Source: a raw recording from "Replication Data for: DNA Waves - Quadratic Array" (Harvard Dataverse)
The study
Cell-free polymer biophysics. Purified, fluorescently stained DNA solutions are pushed by pressure through a square array of fixed micropillars and filmed. DNA length, concentration, buffer and pressure vary between recordings. Nothing is alive or enzymatically active.

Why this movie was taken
It is one of many conditions in the collection, not chosen for what it shows, and may be uneventful. Phage lambda DNA (48.5 kbp), 400 ng/uL in 5x TE with beta-mercaptoethanol (inferred 3%), nominal pressure 1000 mbar; when pressure was switched on or off is unknown. Field: mid-array (inferred from file name). Single widefield view, 4x. Grey is DNA-bound dye (YOYO-1 per the paper); brightness roughly follows local DNA amount and illumination. Pillars (about 18 um pitch) and channel walls are dark. About 4 um/pixel (inferred). 450 consecutive raw frames, 21.0 ms apart, 19 ms exposure, 26.46 to 35.91 s of a 62 s recording. One fixed contrast, gamma 0.8; brightness is not comparable with other movies. Single molecules are not resolved, flow direction along the channel is not recorded, and fluid can pass several pillars between frames.

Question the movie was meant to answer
How is DNA fluorescence distributed across the pillar array under this pressure, and does that distribution change over time?

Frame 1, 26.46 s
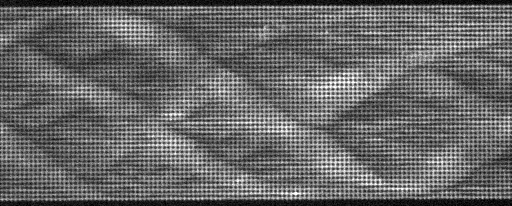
The system is a crowded solution of phage lambda DNA, pushed by pressure through a square lattice of fixed pillars. Each molecule is a flexible coil with a contour length of about 16 µm, close to the pillar pitch. At 400 ng/µL in this buffer, about four times the overlap concentration [PMC10893274], neighbouring coils interpenetrate and may begin to entangle. Flow between pillars repeatedly shears and stretches such chains; if they cannot relax before reaching the next pillar, they store elastic tension. In other polymer solutions, that tension can destabilize flow even with negligible inertia. The recording asks whether DNA stays evenly spread or reorganizes, and whether any pattern persists.

The DNA is already unevenly distributed. DNA-rich bands many pillars wide cross the array obliquely, slanting both ways and meeting in places, with DNA-poorer regions between them. Some bands reach a side wall. Dye is present around pillars in both rich and poor regions, so the contrast reflects partial enrichment rather than empty fluid. In poor regions it keeps to streaks along the open lanes, while the sheltered gaps between successive pillars of a row lose most. In square arrays carrying this kind of solution, those gaps hold vortices that gather and shed DNA [PMC10893274].

This organization over many pitches probably reflects collective, flow-driven viscoelastic behaviour, though incomplete mixing or slow-moving, trapped DNA could contribute. One frame cannot show whether the bands travel, or which way the fluid flows.

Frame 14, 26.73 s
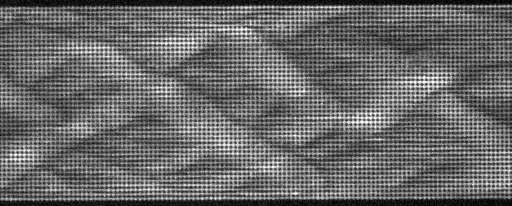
The DNA-rich bands are travelling, which argues against slow-moving, trapped DNA as the main source of the pattern. Enriched regions, both in mid-channel and along the side walls, advance the same way along the channel, toward the right, by about 20 pillar pitches in 0.27 s, or roughly 1.3 mm/s. A few small bright deposits, including one beside the lower wall, stay put, so the array itself is stationary.

The bands also reorganize as they travel. In the close-up, the DNA-rich junction moves downstream of its earlier place, while the descending band that ran through it toward the lower wall weakens. By the end, dense DNA at that junction connects mainly to the oppositely slanted band, making a V. Rigid drift of a poorly mixed solution would not easily do this. Stretched, entangled chains probably redirect flow locally, so DNA redistributes between lanes. Whether the pattern moves with the fluid or as a wave through it, even against it, remains unresolved.

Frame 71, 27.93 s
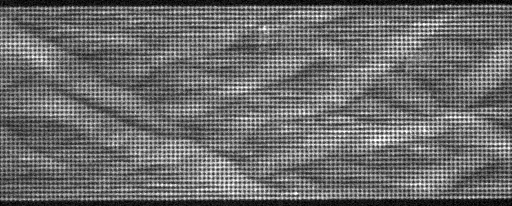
The DNA solution keeps producing travelling bands, so the uneven distribution is a sustained state whose individual pieces are short-lived. Bands still advance the same way, to the right, at roughly 1.1 mm/s, which replaces about two thirds of the field's pattern in this interval. Much of the present network therefore entered from the left, including the long descending band that now runs to the lower wall, with a narrow DNA-poor seam beside it.

DNA also redistributes as it travels. From about 27.1 to 27.25 s, bands in the middle lanes of the downstream half dissolve into lane-aligned streaks. Behind them a broad ascending band with a dense knot crosses mid-channel from about 27.3 s, then breaks into weaker segments and streaks by the end. In the close-up, the same pillars pass from DNA-rich to DNA-poor within about 0.2 to 0.4 s.

The bands cross one pitch in about 16 ms, whereas a relaxation time of 1.43 s was measured for such a solution [PMC10893274], so chain tension could carry over many pillars and keep renewing the bands. Band speed need not be fluid speed: in a related array with triangular pillars, DNA waves formed only at mean flows of roughly 3 mm/s or more [PMC10603618]. Fluid speed here is unmeasured, and uneven supply from upstream could still contribute.

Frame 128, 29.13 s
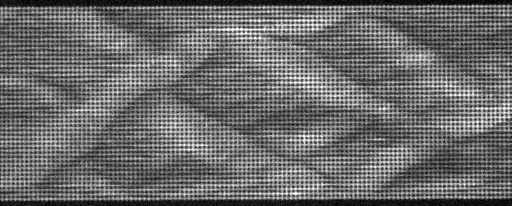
The DNA keeps redistributing between travelling bands of opposite slant, and neither slant wins for long. At about 28.5 to 28.7 s, separate DNA-rich patches join into an ascending chain that crosses a descending band in mid-channel. Within another 0.2 s, the chain has largely broken up and a long descending band dominates. By 29.13 s, a new ascending band meets this one near the upper side wall, making a roof shape around DNA-poor regions.

Dense knots still advance at about 1.1 mm/s, so the same pressure-driven state seems to persist. Several bands now show a sharper, DNA-poor border on the side facing their travel and a more gradual fade behind. That asymmetry would fit a front where stretched chains build up and then recoil behind it, probably as a viscoelastic wave, though sharp shear between faster and slower lanes could also produce it. Near-equal use of both slants would be expected from a lattice that is symmetric about the channel axis.

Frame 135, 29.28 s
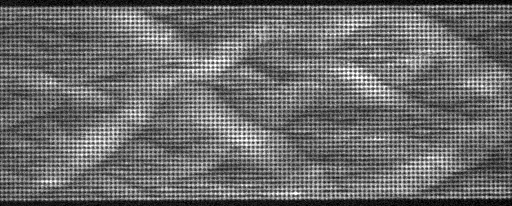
The DNA network changes its connections within about 0.15 s: one roof-shaped pair of bands comes apart as an X-shaped crossing forms upstream. The DNA-rich apex near the upper wall thins out from about 29.20 s, and its descending arm shrinks to a compact, sharp-edged segment. Meanwhile the ascending band gathers into a dense knot as a descending band from the upper wall reaches it, and another descending band below strengthens to complete the X.

Enrichment in some places and loss in others at the same time argues against a change in illumination or overall DNA supply. Bands still travel the same way, at roughly 1 to 1.4 mm/s, and both slants persist through the crossing. Where bands meet, converging flow probably crowds stretched, entangled chains, although bands overlapping in depth would also look denser. The faded arm may mark chains relaxing or being carried into neighbouring lanes; molecular stretch is not visible here.

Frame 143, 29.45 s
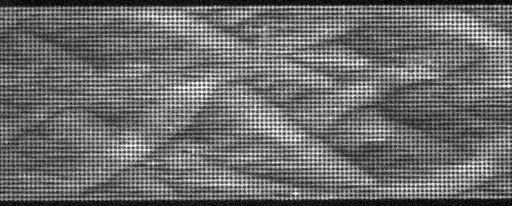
The DNA-rich X comes apart, and descending bands now outlast the ascending one. The ascending arm beyond the crossing loses its enrichment over about 0.1 s. Upstream of the crossing, the rest of that band thins into two compact DNA-rich knots, one in mid-channel and one nearer the lower wall. Meanwhile, the descending band from the upper wall lengthens and feeds into lane-aligned streaks, and the lower descending band extends until it reaches the lower wall with a sharp DNA-poor border ahead of it.

Knots and bands still travel right at about 0.8 to 1.1 mm/s, while the crossing briefly moves somewhat faster before dissolving. A junction that shifts relative to its arms behaves like a moving intersection of two fronts rather than a lasting clump of entangled DNA. Crowding at the crossing is therefore probably temporary, ending as chains are redirected into neighbouring lanes and perhaps partly recoil. Loss in depth overlap could contribute, and neither chain tension nor fluid speed is visible here.

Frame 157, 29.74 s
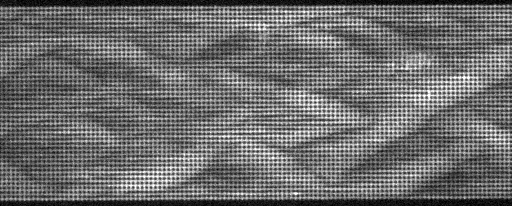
The DNA network swaps its dominant slant again: the ascending direction recovers as the long descending band fails. By about 29.55 s the band's end near the lower wall has pinched off, and by 29.60 s that piece has dispersed. Meanwhile a faint ascending segment already present downstream, ahead of the failing band, gains DNA and lengthens toward the lower wall, making a long, dense band by 29.74 s with a DNA-poor border ahead. The surviving upper stretch of the descending band regains enrichment from about 29.70 s and feeds into it, forming a V. The recovery therefore grows from a separate weak segment rather than from the arm of the dissolved crossing, which suggests that faint bands can be amplified in place as they travel.

Upstream, the two knots link with DNA-rich solution at the lower wall into one ascending band by 29.64 s, but its mid-channel part then thins.

Features travel right at about 1 to 1.4 mm/s, past small stationary deposits, so the bands are not anchored there. Probably, tension in the chains steers flow alternately along the two oblique directions; this remains inferred.

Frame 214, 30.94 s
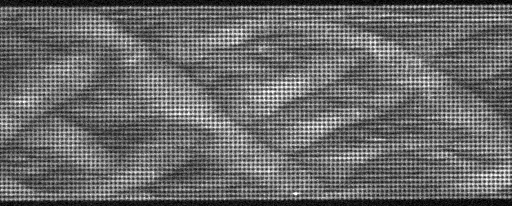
The DNA solution now organizes into longer-lived descending fronts, while the opposite slant is reduced to fragments between them. The long ascending band breaks up and leaves downstream by about 30.1 s, and a new V briefly rebuilds that slant near 30.33 s. From then on, descending segments upstream join and strengthen into a front that runs nearly from wall to wall, keeping its form and tilt for roughly 0.5 s. A second, roughly parallel descending band travels ahead of it from about 30.54 s. Short ascending DNA-rich segments lie stacked between the two.

Both fronts move right at about 0.9 to 1.2 mm/s, as earlier bands did, and keep a DNA-poor border ahead. Stable shape during travel supports a propagating front rather than random clumping. Probably, chain tension sustains each front as new DNA passes through it, though fluid speed remains unmeasured. One slant can thus dominate for about half a second, but whether this favours one side lastingly is unknown.

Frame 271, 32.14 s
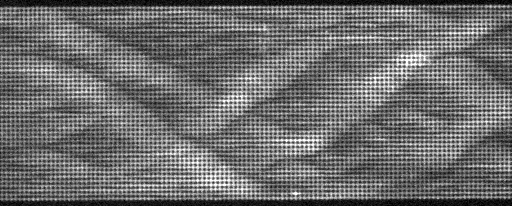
The DNA solution keeps renewing its descending fronts before the opposite slant recovers downstream. The earlier wall-to-wall front first loses its lower half by about 31.15 s and dissolves into lane-aligned streaks by 31.24 s. Just behind it, upstream DNA-rich segments have lined up by 31.3 s into a replacement of similar length. This band then crosses much of the field until about 31.93 s, thinning and becoming steeper, because its part nearer the upper wall advances at about 1.2 mm/s and its lower part at only about 0.7 mm/s. By 32.14 s it has lost its continuity. Two ascending bands that already flanked it now stand out, the downstream one carrying a dense knot, while two parallel descending bands enter upstream.

The pattern as a whole still travels right at about 1.2 mm/s. The changing tilt shows that a front's parts are not rigidly coupled: unequal lane speeds can deform it while it stays continuous, so any cohesion from tension in the chains is loose. The ascending recovery argues against a lasting preference for one slant. The array therefore remains in a fluctuating state, without an evident trend toward even mixing.

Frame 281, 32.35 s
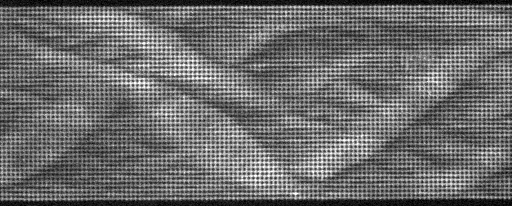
The DNA network rebuilds a V at the lower side wall while descending fronts replace one ascending band. The mid-channel ascending band loses its enrichment by about 32.29 s, as the upper descending band strengthens and lengthens into that region. Downstream, the dense knot disperses, but a lane-aligned DNA-rich patch lower in the same band grows into an oblique limb reaching toward the lower wall by 32.35 s. This ascending band therefore outlives its densest knot, suggesting that enrichment shifts along a front.

Features still travel right at about 0.7 to 1.5 mm/s. In both descending fronts the end nearer the lower wall lags the upper part, so they steepen slightly, as the preceding front did. Wall drag or interaction with the ascending limb could cause this. Upstream, another ascending band enters behind a DNA-poor border, renewing that slant. Probably, tension in the chains redirects flow where fronts meet, though neither tension nor fluid speed is visible.

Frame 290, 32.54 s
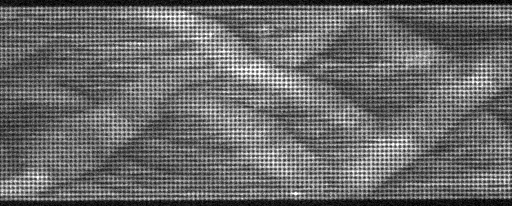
The DNA network now swaps partners along its descending fronts. The upper front lengthens obliquely and joins the ascending limb inside the channel, while the lower front, which had formed the V at the wall, weakens. By about 32.48 s its upper part has faded, and the upstream ascending band extends into those lanes, making a roof shape with the remnant. A dense area also builds where that ascending band meets the lower wall. Downstream, a short descending segment emerges near the upper wall, partly overlapping a stationary deposit.

In the close-up, the dense knot moves about 15 pitches downstream, roughly 1.4 mm/s, while the DNA-poor border ahead of the same front, the lower front and the ascending limb all advance at about 0.9 to 1.2 mm/s. The knot thus outruns its own front, so DNA is shifting along the front, whereas the fronts themselves barely close on one another. The new junction therefore forms mainly by the upper front extending. Probably, tension in the chains is lost along one oblique path and builds along another; stress is not visible here.

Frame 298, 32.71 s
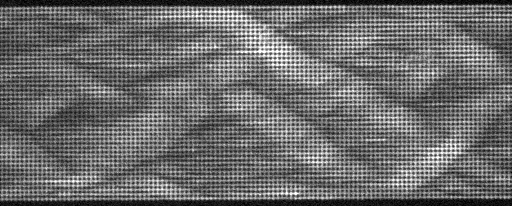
The DNA network keeps the rewired V but shifts enrichment along its fronts, and the fading lower front recovers. In the close-up, the upper descending front starts with its dense stretch in mid-channel. From about 32.63 s, the stretch nearer the upper wall gathers DNA, while the part leading to the ascending limb thins. The front outlasts these changes, so different DNA-rich stretches can sustain it in turn. The limb becomes densest around 32.65 s, then narrows.

The lower front brightens into a compact descending segment with a distinct upstream end by 32.69 s, so last note's weakening was temporary. It still forms a roof with the upstream ascending band.

These features mostly travel right at about 1.0 to 1.3 mm/s, with no front consistently faster than the others, so overtaking explains little here. Redistribution between lanes, probably steered by tension in the chains, fits better, though DNA moving in depth could contribute. A new short descending segment beside the lower wall upstream shows renewal continuing.

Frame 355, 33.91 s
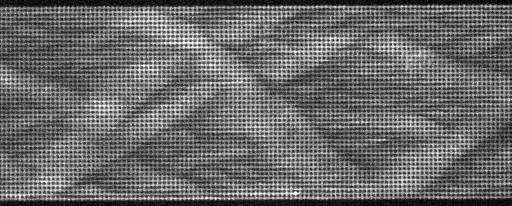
The DNA solution builds its most durable front so far. The old upper descending front first joins the upstream ascending band in a broad roof, but its enriched arm fragments downstream by 33.11 s. The ascending band outlasts it, gathering into separate knots by 33.32 s before dispersing. Meanwhile a new descending front enters upstream, its leading end near the lower wall already visible by about 32.9 s. It spans nearly wall to wall by 33.32 s and remains traceable to 33.91 s, about 1 s after its entry.

This front advances right at about 0.9 to 1.1 mm/s behind a persistent DNA-poor border, its upper part slightly faster than its lower, so it steepens. Its densest stretch shifts from mid-channel toward the upper wall and its lower half becomes broad and diffuse. The sharp border therefore does not depend on one dense clump. Two parallel ascending bands now meet the front from behind, and another ascending segment ahead nearly completes an X.

Tension in the chains probably maintains the front while DNA redistributes along it, although coherent transport of an upstream concentration pattern remains possible. Both slants persist, without evident mixing toward uniformity.

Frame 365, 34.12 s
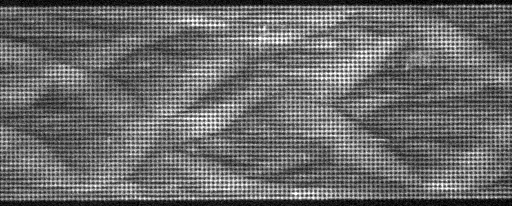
The DNA solution loses its most durable front piecemeal: the half toward the upper wall fails while the lower half persists. From about 34.02 s, the dense upper stretch flattens into lane-aligned streaks, some beside a stationary spot, and the oblique link to mid-channel is lost by 34.12 s. The lower half, previously broad and diffuse, narrows and gains contrast behind its DNA-poor border, still advancing right at about 0.9 to 1.0 mm/s.

As that link fails, the ascending arm just ahead becomes dense. It now joins the lower half in a chevron pointing upstream, enclosing DNA-poor solution. In the close-up, the following ascending bands advance at about 1.0 to 1.1 mm/s and stay separated by a DNA-poor seam.

The speed difference would close only one or two pitches in this interval, so overtaking hardly explains the failure, although those bands already touched the front from behind. Probably, tension in the chains shifted onto the other oblique path there; DNA moving in depth could contribute. A front need not keep wall-to-wall continuity to persist.

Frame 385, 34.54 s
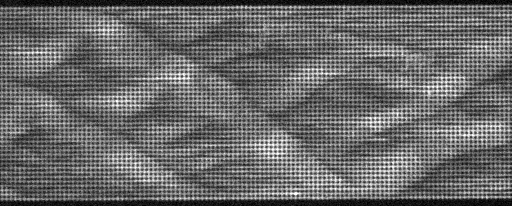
The DNA solution replaces the failing front with a new, nearly wall-to-wall descending one. The old front's lower half fragments by about 34.33 s, so splitting delayed its loss only briefly. The ascending bands behind it also lose definition as their dense knot flattens into lane-aligned streaks by 34.33 to 34.39 s.

Meanwhile, by 34.27 s, enriched stretches entering near the upper wall line up with an existing descending segment near the lower wall. The new front then advances right at roughly 1.1 mm/s behind a DNA-poor border, and a parallel one follows. In the close-up, its diffuse lower half gathers a dense knot between 34.39 and 34.54 s, so enrichment develops within an established front. Downstream, ascending fragments regain contrast, and one meets this front near the lower wall in a V.

Linking of pre-existing segments suggests that fronts can grow by joining, probably because tension in entangled chains aligns neighbouring flow disturbances. Unequal transport of DNA-rich regions could also align them; stress is not visible here.

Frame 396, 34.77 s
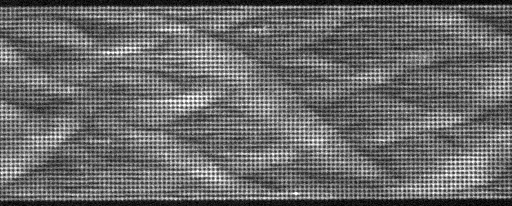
The DNA solution consolidates its newest descending front while the parallel one behind loses its upper part. In the leading front, separate dense knots spread into a broader, more continuous band by 34.77 s, running almost from wall to wall behind its DNA-poor border. The lower knot is already diffuse by about 34.65 s and a weaker one reappears later, so enrichment moves along the front without breaking it. Upstream, an ascending band enters from about 34.65 s; the following front fades where they meet and its remnant forms a roof with the newcomer.

Behind the leading front, ascending patches advance at about 1.1 to 1.25 mm/s, close to the front's own 0.8 to 1.2 mm/s, and flatten into lane-aligned lenses. They gain little on it, and one lies close behind its rear while the front stays whole. Near the lower wall, the ascending limb of the V becomes dense, then begins to pull ahead at about 1.3 mm/s.

Probably, tension shared by overlapping chains evens out the front, though dispersion between lanes could also spread its knots.

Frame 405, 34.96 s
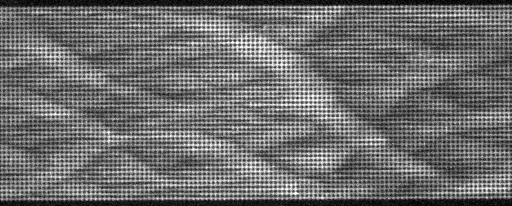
The DNA solution re-concentrates its leading descending front, so the evening-out in my last note was temporary. From about 34.79 s, the stretch toward the upper wall gathers DNA, becoming a broad dense segment behind a sharper DNA-poor border by 34.84 s. Mid-channel enrichment follows by 34.96 s, while the lower half narrows. The whole front still advances right at about 1.1 to 1.2 mm/s with little change in tilt.

The ascending patch behind it flattens and disperses into lane-aligned streaks after 34.88 s. In the close-up, these streaks reach the mid-channel stretch as it becomes denser. The front may therefore take up DNA from behind, although dispersal and independent enrichment could coincide.

Upstream, the ascending band weakens while new descending segments enter; one meets the following front's remnant, partly restoring it. Tension in entangled chains probably keeps the oblique path intact while its DNA content shifts, favouring descending fronts for now.

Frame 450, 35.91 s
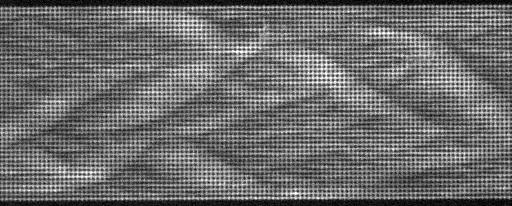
The DNA solution replaces its leading descending front once more, and the opposite slant then recovers upstream. By 35.13 s, the following front has rejoined its parts into a nearly wall-to-wall band, while the former leader breaks into separate patches by 35.28 s. The successor concentrates DNA toward the upper wall by 35.43 s as its lower half thins. Its upper part stays traceable to 35.91 s, travelling right at about 0.9 to 1.3 mm/s. Ascending bands entering behind it lengthen from about 35.43 s and meet it in a roof by 35.59 s; a newer descending segment then meets the upper end of the long ascending arm, making a chevron that points the way the bands travel. Downstream, another descending front gains contrast by 35.91 s.

Throughout the recorded interval, fronts fail and reform without a clear trend toward uniformity or lasting preference for one slant: both carry nearly equal shares of the contrast. Elastic tension in the stretched chains remains the likeliest driver. Uneven upstream supply is a weaker alternative, because in the same preparation at 750 mbar DNA enters the array almost evenly and bands grow only along the pillars. Neither stress nor fluid speed was measured here.

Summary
Purified lambda DNA, crowded enough that neighbouring coils overlap, is pushed between fixed pillars and does not stay evenly spread. Throughout 26.46 to 35.91 s it forms oblique DNA-rich bands of both slants, with DNA-poor regions between them. The pattern travels right at a steady 1.1 to 1.2 mm/s, past stationary deposits, with most features between 0.7 and 1.5 mm/s. Bands join into V, roof and X shapes that last tenths of a second: an X forms by 29.28 s and comes apart by 29.45 s. Descending fronts moderately dominate from about 30.4 to 31.5 s, and ascending bands stand out again by 32.14 s. The most durable front enters by about 32.9 s, spans the channel by 33.32 s, loses its upper half from 34.02 s and is gone by about 34.33 s. Successors replace it, and ascending bands re-enter upstream from 35.43 s.

The likeliest mechanism is elastic: chains stretched repeatedly between pillars cannot relax fully (a relaxation time of 1.43 s was measured for such a solution, PMC10893274), and their tension redirects flow. Uneven upstream supply is less likely, because in the same preparation at 750 mbar DNA enters the array almost evenly and contrast grows from about 2% to 15% over the first 2 mm of pillars. Neither tension nor fluid speed was measured.

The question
The movie answers the descriptive question clearly. DNA fluorescence is distributed in oblique bands many pillars wide, over finer lane-aligned streaks; poorer regions keep dye, mainly in the open lanes, while gaps between successive pillars of a row lose most. The distribution changes continually: bands travel, break and reconnect, as the frames at 29.28, 32.35, 34.12 and 35.91 s show. The type of pattern does not change: contrast is about 16% at both ends of the recording, and the two slants carry nearly equal shares overall. Equal use of mirrored orientations was also reported for circular pillars (PMC10603618).

Pressure matters. In the same preparation in mid-array, DNA is nearly uniform at 25 mbar (contrast about 1%) and shows only faint lane-aligned streaks at 250 mbar (about 2.5%), against about 17% over this whole recording. When pressure was applied is unknown, and each condition is one recording. Brightness shows relative, depth-summed DNA amount, not calibrated concentration. The cause is not resolved.

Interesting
1. Bands have a sharp DNA-poor border on the side facing their travel and fade gradually behind (32.35 s, lower descending band). Chains may build up at a front and recoil behind it. The asymmetry is clear over the whole recording, the mechanism uncertain. Tracer beads with polarization imaging would compare fluid speed, front speed and chain alignment; related work found aligned, extended DNA in such waves and none with DNA shorter than the row spacing (PMC10893274).

2. Fronts outlast their densest knots, as enrichment shifts along them (33.3 to 33.9 s; 34.4 to 34.96 s), and one knot outruns its own front's border (32.35 to 32.54 s, 1.4 against about 1.1 mm/s). A front may therefore be a flow structure that DNA passes through. I am moderately confident of the shift and less of the cause. Sparse, differently labelled lambda DNA would show whether molecules stay with a front.

3. Some fronts deform without breaking at once: one steepens from 31.3 to 31.9 s because its upper part travels faster than its lower, while others keep their tilt (30.4 to 30.9 s; 34.77 to 34.96 s). Lanes are therefore only loosely coupled. The steepening is clear; wall drag or a changing flow direction could cause it. Velocity maps across the lanes would tell.

4. Crossings dissolve quickly while neighbouring bands survive (29.28 to 29.45 s), suggesting temporary crowding rather than lasting clumps. Confidence is moderate, because bands could overlap in depth; confocal imaging would separate these.

